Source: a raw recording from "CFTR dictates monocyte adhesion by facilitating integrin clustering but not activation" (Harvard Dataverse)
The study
The authors examine how the chloride channel CFTR, mutated in cystic fibrosis, bears on monocyte adhesion and on integrins. Here monocytes are filmed in a flow chamber, described in the paper as coated with P-selectin and ICAM-1. Their source is not recorded for this assay; other parts of the study use human blood monocytes. These cells received 50 µM CFTR inhibitor (compound and timing not recorded) and no CCL2 (inferred from the folder label).

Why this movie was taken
It is one of many fields recorded on three days, with or without CCL2 and with 0, 10 or 50 µM inhibitor, to compare cell behaviour under flow. 'Rolling' in the file name is the assay, not a description of each cell. Greyscale is transmitted light with DIC-like relief; nothing is fluorescent, so integrins cannot be seen. Dark bands at top and bottom appear to be channel walls. Flow runs right to left (inferred); shear stress and time since flow began are unknown. Every third raw frame is shown: 200 frames, 0.3 s apart, 0 to 59.7 s, about 0.97 µm per pixel (inferred). Cell density differs between fields.

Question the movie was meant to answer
How do monocytes given the CFTR inhibitor, without CCL2, move along or attach to the coated surface under flow?

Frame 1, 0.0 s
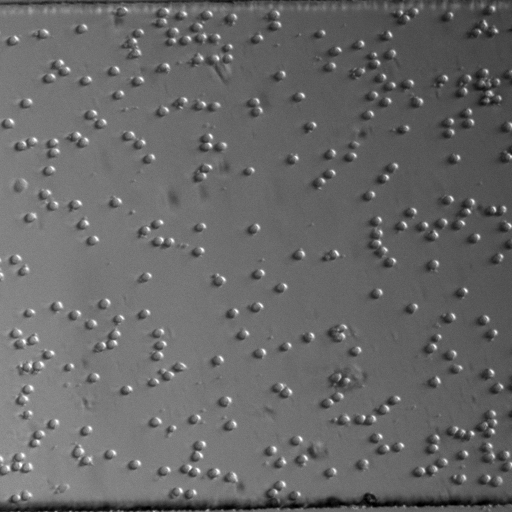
Monocytes under flow are caught by two kinds of bond. P-selectin on the coated wall binds PSGL-1 on the cell's microvilli, and these bonds form and break fast enough to let a cell roll. ICAM-1 binds the β2 integrins LFA-1 and Mac-1, and probably VLA-4 contributes nothing here, since its ligand VCAM-1 is not listed in the coating. In other work, integrins on resting monocytes are mostly bent and low in affinity; chemokines such as CCL2 signal through G proteins to extend them and turn rolling into arrest, although PSGL-1 engagement alone can partly activate LFA-1. Without CCL2, this movie asks how cells given the CFTR inhibitor balance rolling, arrest and release; without the untreated fields, it cannot assign that balance to CFTR.

At the start, a couple of hundred or more monocytes already lie near the wall in one focal plane, so capture or settling preceded filming. Nearly all are round, with no broad lamellipodia, as expected of cells that have not spread. Many sit in pairs and short strings, perhaps because captured cells snag passing ones through L-selectin and PSGL-1, though crowding could also produce this. One frame cannot separate rolling from firmly held cells; displacement along the flow will.

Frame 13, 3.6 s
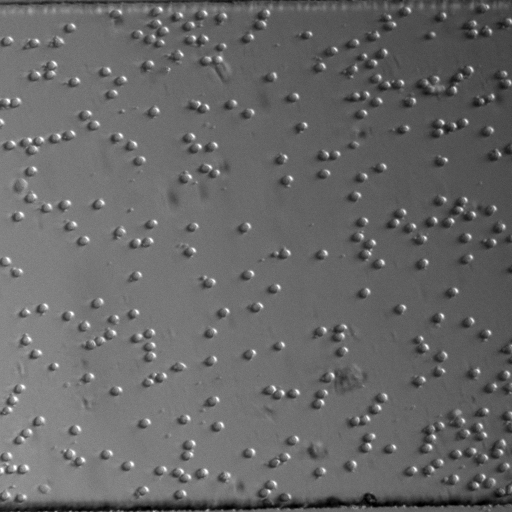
Most monocytes are rolling slowly. They advance downstream by roughly half to one cell diameter in 3.6 s, typically about 1 to 4 µm/s with a median near 2.5, while marks on the chamber surface stay put, so this is not stage drift. Such creeping fits P-selectin–PSGL-1 bonds repeatedly forming at each cell's front and breaking at its rear, although bond turnover itself is invisible here.

Speeds differ between neighbours: in a stacked pair in the upper middle one member covers about 30 µm and the other only about 6 µm, which suggests that at least some groups seen at the start are chance neighbours rather than tightly bound aggregates. A small minority barely shift, including a slightly elongated cell in the lower left. They could be integrin-held, or simply rolling with more selectin bonds or paused; longer tracking must decide. One cell in a lower row is gone within 0.6 s, probably released into faster flow. The rolling cells remain round, with no visible spreading, as expected if integrin adhesion is mostly weak without CCL2.

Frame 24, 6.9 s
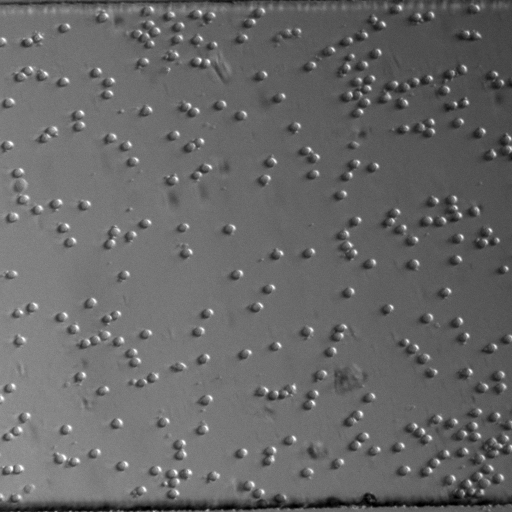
Selectin-type rolling still dominates: most monocytes creep downstream about 4 to 14 µm in 3.3 s, roughly 1 to 4 µm/s, and stay round. A minority look firmly held. The elongated cell in the lower left has still not moved, and a touching pair in the lower right half stays almost in place while the cell just beside it rolls on. Such a contrast under nearly the same local flow points to stronger attachment of those cells, perhaps through integrin–ICAM-1, though extra selectin bonds remain possible.

Cells also exchange with the stream. One rolling cell upstream of the pair vanishes by 4.2 s, as if its last tethers failed. In the same 0.6 s another appears farther downstream, near a short string; it could be the same cell recaptured, but the jump is untracked. It then rolls at about 8 µm/s, faster than the string, and catches up with it. So strings can form by speed differences alone, without cell-to-cell tethering.

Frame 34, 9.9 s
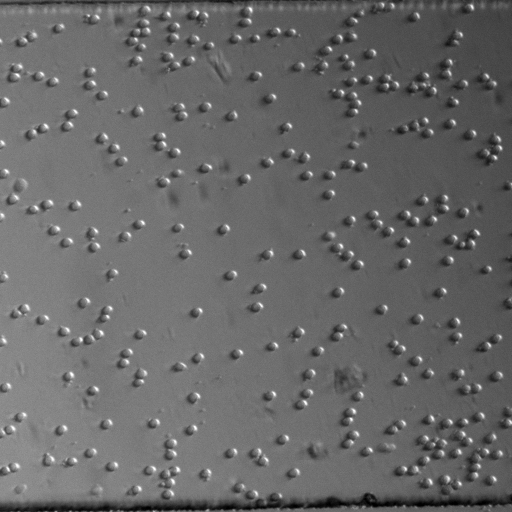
Rolling still dominates, mostly at 1 to 4 µm/s, but bond failure now comes in bursts. A string of four cells in the lower middle creeps along until 9.0 s, breaks up with blurred members at 9.3 s, and has left one round cell by 9.6 s. Three cells were therefore lost within 0.6 s. A passing cell may have struck them, or linked cells may have pulled one another off, so cell-to-cell tethers remain possible even where strings assemble by chance.

Recapture is probably just as quick. Between 7.5 and 7.8 s, blurred cells near the upstream edge disappear and extra cells join a rolling group downstream. Part of that group then hops about 25 µm around 9.3 s and settles again by 9.6 s, as expected if cells lose their tethers briefly and rebind P-selectin.

The elongated cell and the touching pair still have not moved, and a round cell near mid-field also stays put while its neighbour rolls about 9 µm. This minority is consistent with integrin holding, without proving it.

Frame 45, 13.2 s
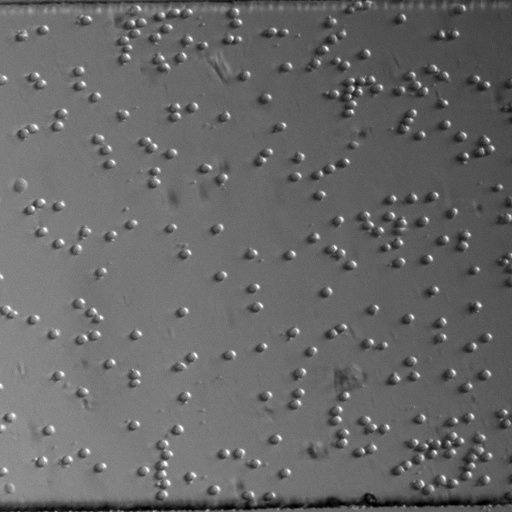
Partial tether failure and rebinding show how loosely the monocytes are held, and rolling still dominates at about 1 to 4 µm/s. A rough-surfaced cell already on the wall at the upstream edge blurs at 10.5 s, slips about 18 µm, and is sharp again by 10.8 s, then rolls at about 5 µm/s. Remaining or new tethers, probably P-selectin–PSGL-1, thus brake it within about 0.3 s without stopping it. Its rough outline may come from ruffles or attached platelets.

Cells already on the wall also seem to act as landing sites. Around 11.4 s a fast, blurred cell that had been rolling about 50 µm upstream reaches a rolling pair in the lower right, and the three then travel together. This fits capture by L-selectin–PSGL-1 between cells, or a simple collision followed by wall binding.

The touching pair now proves only half anchored: from about 12 s its downstream member swings around and away from its fixed partner. That partner, the elongated cell and the stationary mid-field cell remain in place without spreading. Integrin–ICAM-1 holding remains possible but unproven.

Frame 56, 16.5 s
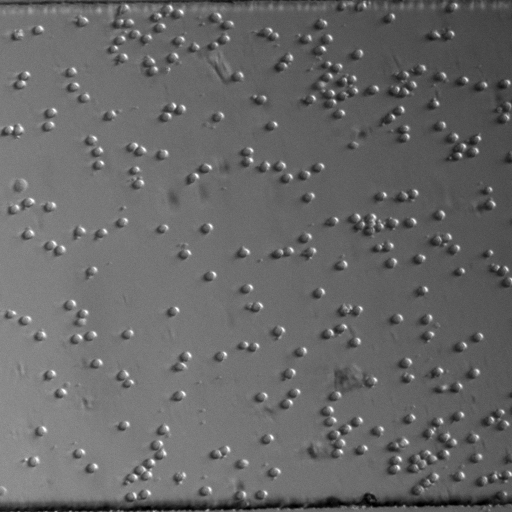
The monocytes now give the clearest evidence so far that losing tethers need not end adhesion. The rough-surfaced cell that entered upstream rolls until 15.0 s, appears only as a faint streak at 15.3 s, and by 15.6 s a similarly rough cell sits just downstream of a rolling round cell, about 110 µm away. Its texture makes it probably the same cell, so it travelled at nearly 200 µm/s or faster before being recaptured. Landing just past another cell suits brief L-selectin–PSGL-1 contact followed by P-selectin binding, though chance landing is possible.

Contact can also precede loss: a smaller cell swings from the upstream to the downstream side of its partner by 15.3 s and is gone by 15.6 s.

Elsewhere rolling continues at about 1 to 4 µm/s, sometimes in jerks, and a column near the lower wall skews as its members advance unequally. The elongated cell, the anchored pair member and a few other cells remain fixed and unspread, so firm holding persists but has not visibly become common.

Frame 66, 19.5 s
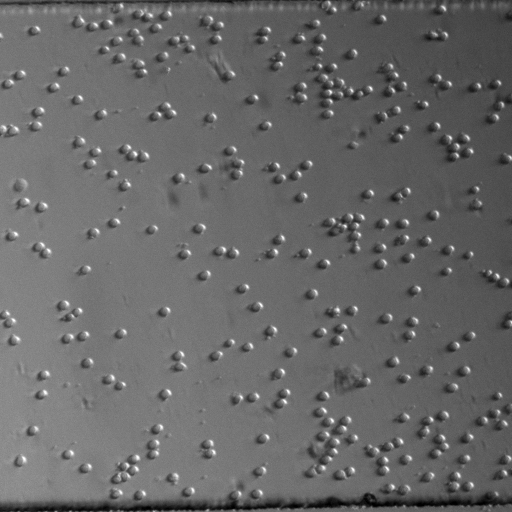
The monocytes now lose wall adhesion and regain it in groups, seen best near the lower wall in the downstream-moving crowd at lower right. Several cells upstream of a slow-rolling pair advance about 20 to 30 µm in 0.6 s and, by 17.1 s, pack against it in a cluster of about ten. That speed, some ten times ordinary rolling, needs tether failure. Much of the cluster shifts downstream again by 18.0 s; some members streak at 18.9 s, and by 19.5 s the column ahead has lengthened, probably with those cells. Slow cells thus act as obstacles and landing sites. Bunched cells may loosen one another by collision or altered local flow, while P-selectin rebinds them.

The cluster's rapid dispersal argues against lasting cell-to-cell adhesion. Likewise, a cell slides past the anchored former pair member at about 6 µm/s without stopping, although brief L-selectin–PSGL-1 contacts remain possible. The anchored cell has not moved, and most others still roll without spreading.

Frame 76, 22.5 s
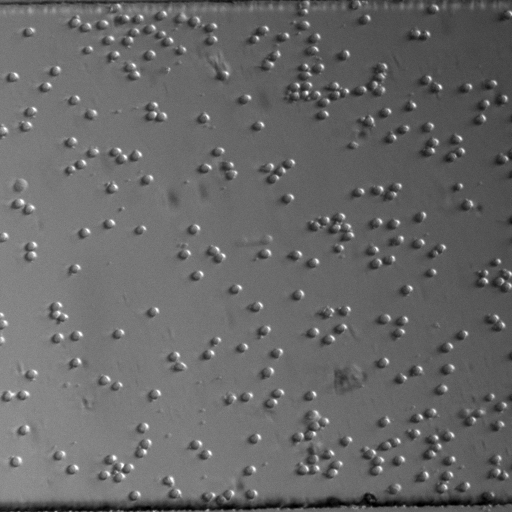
A monocyte shows that a stop under flow need not be integrin arrest. Beside a fixed, textured patch right of mid-field, one cell is nearly still from 19.5 to 21.0 s while neighbours roll on. By 21.6 s it has moved about 12 µm onto the patch, and by 22.2 s it is gone, probably released into the stream. Local P-selectin bonds or a rough deposit could have braked it until the last tethers failed; a brief integrin contact is also possible. By contrast, the elongated cell, the anchored former pair member and the mid-field cell still have not moved after more than 20 s, which makes them better candidates for integrin–ICAM-1 holding.

Elsewhere, rolling continues at mostly 1 to 4 µm/s with no visible spreading. Groups keep changing partners: a trio in the left half turns and packs together, and the dense upper crowd shifts downstream and rearranges. This supports loose contacts between independently rolling cells over stable aggregates.

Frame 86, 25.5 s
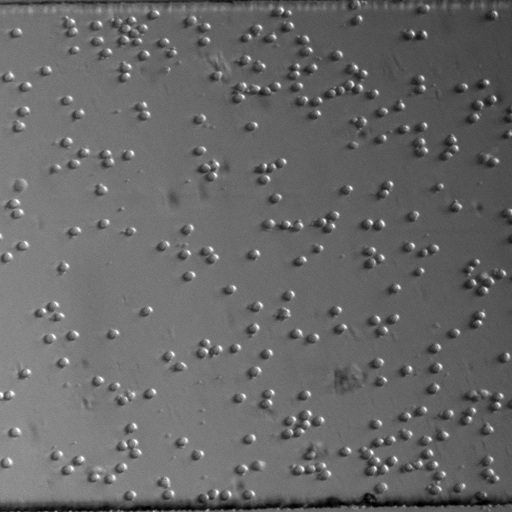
The monocytes are again losing wall tethers and regaining them quickly, and one recapture seems to need no neighbouring cell. A rough-surfaced cell upstream of mid-field sits beside another rolling cell until 23.1 s, blurs at 23.4 s, and is sharp again about 35 µm downstream by 23.7 s. It touches no visible cell where it lands and then rolls at about 4 µm/s, so P-selectin–PSGL-1 bonds to the wall probably caught it unaided. This weakens the idea that recapture usually depends on cell-to-cell contact.

Groups also slip unevenly. The cluster right of mid-field opens from 23.4 s into a downstream row, its leading cells far outrunning those behind, and several cells of the dense upper crowd advance about 45 µm between 22.8 and 23.4 s. Loose crowding fits this better than lasting aggregation.

The elongated cell, the anchored former pair member and the mid-field cell remain fixed after 25 s, still unspread. Integrin–ICAM-1 holding stays plausible for them, but it has not visibly spread to the rolling majority.

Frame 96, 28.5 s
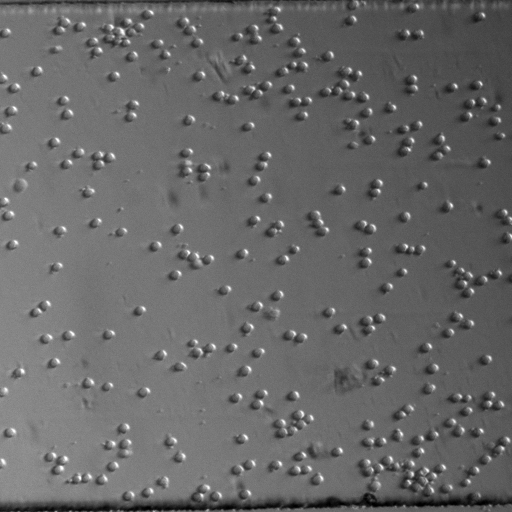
The monocytes keep exchanging rolling for brief release, and here contact seems to promote release as readily as capture. Upstream near the lower wall, cells of a short row jump about 25 µm between 25.5 and 26.1 s, too fast for ordinary rolling, then slow behind a slow-rolling cell. The row's lead cell blurs at 27.9 s, is sharp again against that cell at 28.2 s, and is gone by 28.5 s, while the slow cell stays. Collision or lift over an obstacle could have broken the lead cell's last P-selectin–PSGL-1 bonds. Nearer the wall, a cluster of about ten forms between 27.0 and 27.6 s, probably from cells swept in from upstream, then moves on at roughly 25 µm/s, so its tethers are only partly braking it.

A rough-surfaced cell near mid-field blurs at 28.5 s, perhaps starting to detach. Just downstream, the fixed mid-field cell holds, as do the elongated and anchored cells, all unspread. Most others still roll at about 1 to 5 µm/s, with no visible shift toward arrest.

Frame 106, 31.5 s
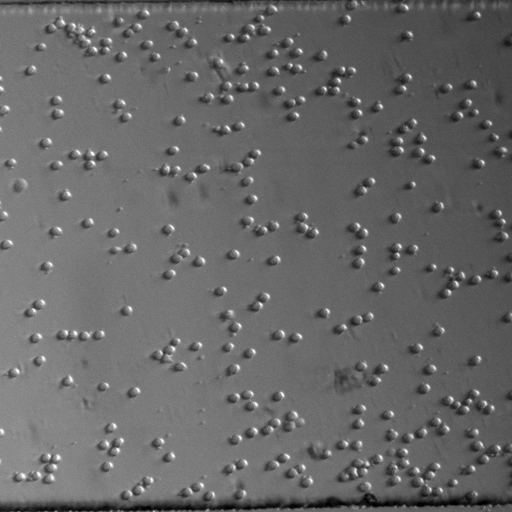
The monocytes show that a firmly held cell can catch another without keeping it. At 29.4 s one cell of a rolling trio reaches the anchored former pair member, crossing about 30 µm in 0.3 s. By 29.7 s it sits on that cell's downstream side, creeps a little farther, and is gone by 30.9 s. Such a brief stop fits a transient L-selectin–PSGL-1 contact or simple obstruction, followed by too few P-selectin bonds to the wall.

The rough-surfaced cell, blurred a moment ago, did not detach: it refocuses against the fixed mid-field cell, slides past it, and moves on, covering about 45 µm in 3 s. Neither collision dislodges the fixed cell that was struck, so these anchors resist impact as well as flow, which is consistent with integrin–ICAM-1 holding. The elongated cell also stays.

In the lower left, two cells appear between rolling neighbours by 31.2 s, making a row of four, so capture continues. Most others still roll, unspread.

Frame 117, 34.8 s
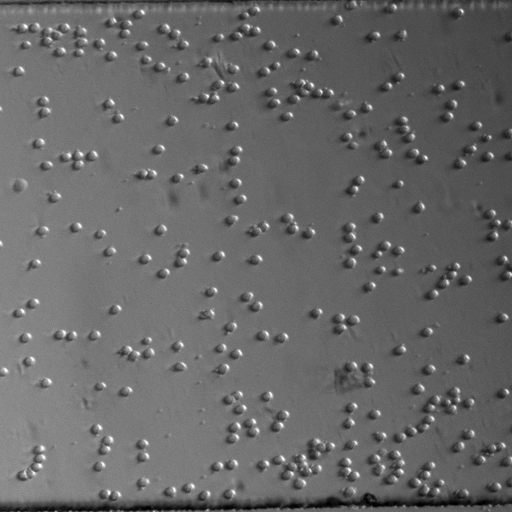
The rolling monocytes are bunching behind slow or fixed obstacles, and one pair shows how. Its trailing cell rolls at about 3 µm/s and its leader at about 1.5 µm/s, so they draw together by 34.2 s. The trailing cell then blurs at 34.5 s, passes its leader and, by 34.8 s, sits about 20 µm on against the anchored former pair member, while the leader stays where it was. Running up against a slower cell, or the flow disturbed around it, may have broken the trailing cell's last P-selectin–PSGL-1 bonds; obstruction or brief L-selectin–PSGL-1 contact could then stop it. The anchor again holds.

Nearer the lower wall, cells also gather on a fixed, textured deposit, and a clump of several monocytes appears just downstream by 34.8 s, probably swept from the crowd upstream. Roughness or altered local flow could collect cells without integrin activation.

Release continues too: the lower-left row of four is down to three. The elongated and mid-field cells remain fixed, and most others roll unspread, so there is still no general shift to arrest.

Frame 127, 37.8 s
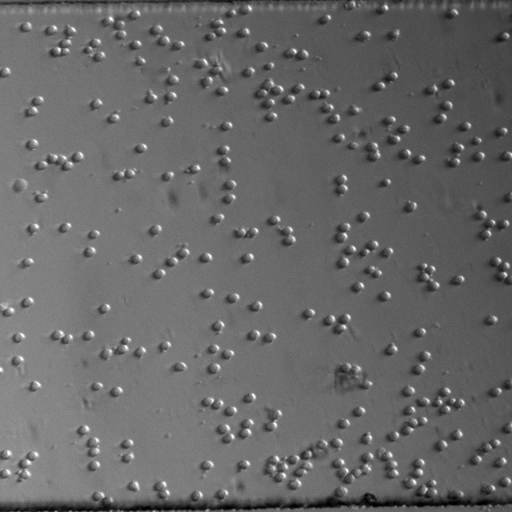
The monocytes here show that even long holding can fail. A round cell left of centre in the upper half, which had moved only about 2 µm in the first half minute, starts downstream at about 2 µm/s, passing from near-arrest into slow rolling without visible spreading. Its few bonds, integrin or selectin, were evidently reversible.

Failing tethers elsewhere have both outcomes. In the right half, one cell leaves its slanting group, blurs at 35.1 s and jumps about 25 µm by 35.4 s. By 35.7 s it is sharp again with no neighbour touching it, then rolls at roughly 8 µm/s, so the wall alone, probably through P-selectin–PSGL-1, can recapture it. Below the textured patch, another cell blurs at 36.9 s and is gone by 37.2 s.

The cell stopped beside the anchored former pair member creeps on past it at about 3 µm/s and its slower partner follows, so contact there is brief. The anchor, the elongated cell and the mid-field cell still hold. On the patch, one cell advances only a few micrometres while two neighbours draw together. Near the lower wall, the clump breaks up from about 35.7 s, and many cells regather downstream. Rolling without spreading still dominates.

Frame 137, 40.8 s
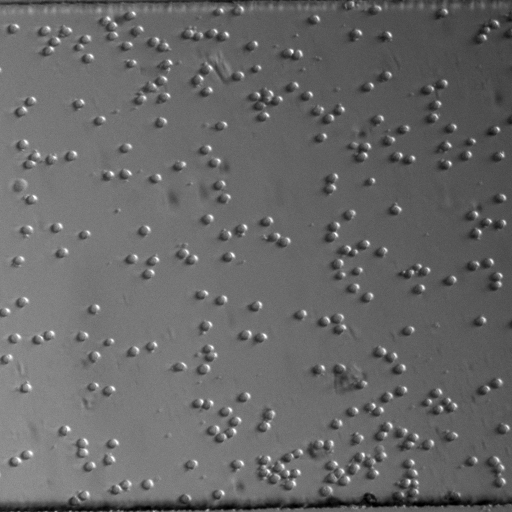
The monocytes again show that a rough surface slows them without holding them all. On the textured patch, the crowded pair comes apart: the upstream cell slips around its partner at 38.7 s, is off the downstream edge by 39.0 s and rolls away at about 6 µm/s, while the partner stays almost still. This supports local braking by uneven P-selectin bonds or disturbed flow, though a brief integrin hold remains possible for the remaining cell.

Upstream of the patch, a cell streaks at 38.7 s and by 39.0 s sits behind a bumpy cell, about 22 µm along. It then rolls at about 5 µm/s, so recapture quickly restores normal rolling. Toward the lower wall, a column tips into a slanting row around 40.2 s: its rear cell hardly moves as others jump roughly 10 to 20 µm, which argues against strong links between them.

The large cluster near that wall stays bunched for now, drifting at about 2 µm/s. The upper-half cell that had begun to give way now rolls at about 6 µm/s. The elongated, anchored and mid-field cells still hold, unspread, and rolling remains the rule.

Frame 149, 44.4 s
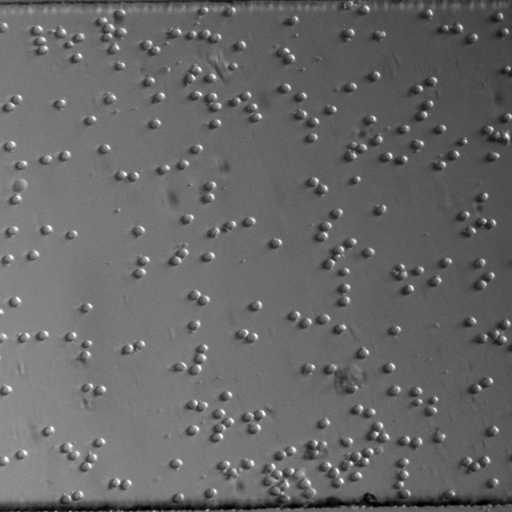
The monocytes lose wall adhesion one by one, and here contact with a neighbour neither prevents nor clearly triggers it. Just upstream of the textured patch, one of a touching pair blurs at 41.4 s and is gone by 41.7 s, while its partner rolls on at about 4 µm/s. A second cell nearby blurs at 43.8 s with nothing visibly touching it and is gone by 44.1 s. Chance failure of the last P-selectin–PSGL-1 bonds, perhaps aided by flow disturbed around the patch, would explain both.

The nearly still cell on the patch has now crept about 8 µm, so its pause was slow rolling, weakening the integrin-hold option I kept open.

The packed group in the upper middle hops about 20 µm by 42.0 s and opens into a row by 43.8 s, and new clusters enter from upstream, replenishing the rolling population. Meanwhile, neighbours roll away from the anchored former pair member, which stays put, as do the elongated and mid-field cells. All remain unspread, with no general shift to arrest.

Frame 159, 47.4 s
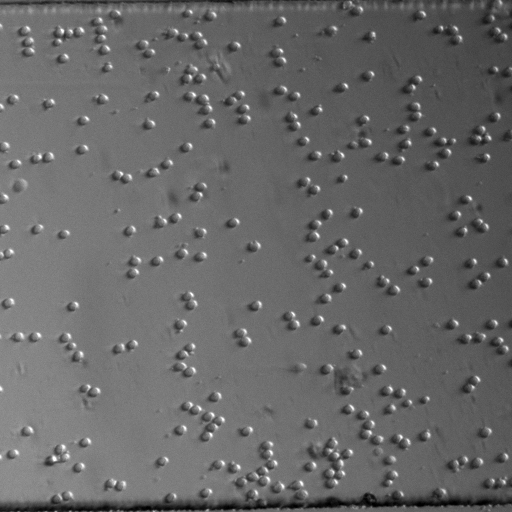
The monocytes show both results of tether failure, recapture and loss. Upstream of mid-field, a small cell leaves its rough-surfaced partner, blurs at 45.9 s and is sharp again by 46.2 s, about 22 µm from where it started. It lands touching no visible cell and then rolls at about 4 µm/s, which again suggests that P-selectin–PSGL-1 bonds to the wall can suffice. In contrast, two members of a trio toward the lower wall vanish together between 45.6 and 45.9 s, while the third rolls on at about 2 µm/s. Their joint loss fits collision or mutual pulling.

The cells gathered on the deposit near the lower wall also leave it between 45.3 and 45.6 s, so that hold was temporary, and by 47.4 s others crowd its upstream side. Downstream of the textured patch, a slow roller blurs at 47.4 s, perhaps lifting off. The elongated, anchored and mid-field cells still hold, unspread, so the fixed minority persists without visible growth.

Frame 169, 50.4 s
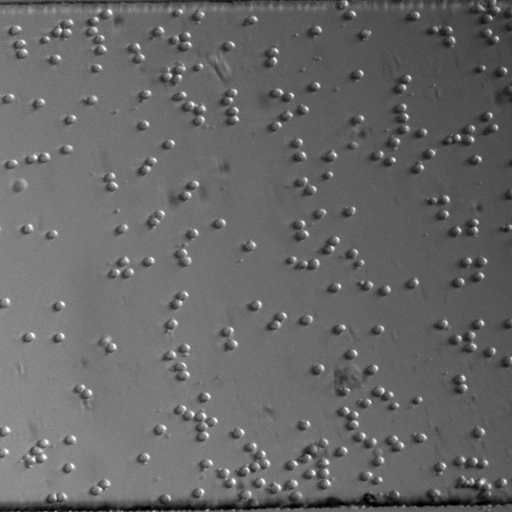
The monocytes show that adhesion can fail soon after contact, some time later, or with no contact at all. In the right half, one cell of a trio jumps about 14 µm by 48.0 s and stops against a slow roller. The slow roller is gone by 48.6 s, and the jumper blurs at 49.8 s and is gone by 50.1 s. Collision or disturbed flow may have overloaded the first cell's P-selectin–PSGL-1 bonds. Farther downstream, another cell rolls away from its slower partner, blurs at 49.2 s and vanishes by 49.5 s, untouched.

The blurred roller below the textured patch did detach. Blurring is not always release, though: a cell between the first two sites blurs at 48.3 s, slips about 10 µm, refocuses and keeps rolling at about 3 µm/s, as if some tethers held.

The anchored former pair member, the mid-field cell and the elongated lower-left cell all remain fixed. Rolling cells now crowd around the elongated one, yet it has not shifted, so its hold resists contact as well as flow, as integrin–ICAM-1 bonds could.

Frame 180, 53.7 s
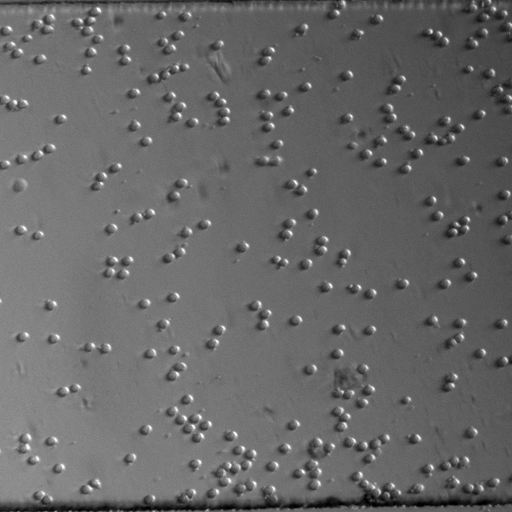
The monocytes gather again at the textured patch, which slows rolling cells without capturing them firmly. A trio just upstream rearranges as one cell slips around its partner by 51.0 s. By 53.7 s one of them sits beside a cell that has crept only about 5 µm along the patch edge. A small cell behind them, touching none, is gone by about 52.2 s, so P-selectin–PSGL-1 bonds still fail without visible contact.

Tether failure also moves cells in groups. Near the lower wall, several cells collect around 52.5 s, probably swept from the crowd upstream. In the upper middle, two rolling cells about 35 µm apart at 53.4 s have left their places by 53.7 s and lie blurred side by side farther downstream. Most simply, the upstream cell lost its tethers, flew about 45 µm and knocked the other loose, so collision can break a neighbour's bonds.

The mid-field cell holds as a rolling pair reaches it at about 4 µm/s, and the anchored former pair member also stays. Both remain round after more than 50 s: stable adhesion without visible spreading, consistent with integrin–ICAM-1 holding in a rare few.

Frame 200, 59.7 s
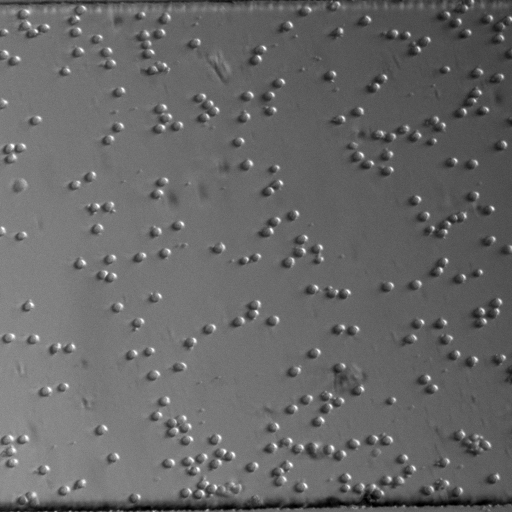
The monocytes end the minute as they began, rolling without visible spreading and with no general shift to arrest. A touching pair upstream of the textured patch separates, one member rolling at about 6 µm/s and the other at 2 µm/s, as expected if each depends on its own P-selectin–PSGL-1 bonds. On the patch, one cell pauses, slips about 11 µm by 55.8 s, then creeps at about 3 µm/s, so the patch again slows without arresting. Left of mid-field, a cell that had crept only about 0.1 µm/s for some 40 s rolls again at about 2 µm/s: near-arrest is reversible here.

Near the lower wall, a cluster of about eight enters by 56.7 s and surges roughly 25 µm after 58.8 s, ending against a slow roller: partial tether failure, then braking.

The mid-field cell shifts by no more than about 1 µm while a pair slides past, its nearer member at about 2 µm/s. The anchored former pair member and the elongated cell also hold. These rare cells could be integrin-held without CCL2, but integrin activity was not measured, and one inhibitor-treated field cannot show what CFTR contributes.

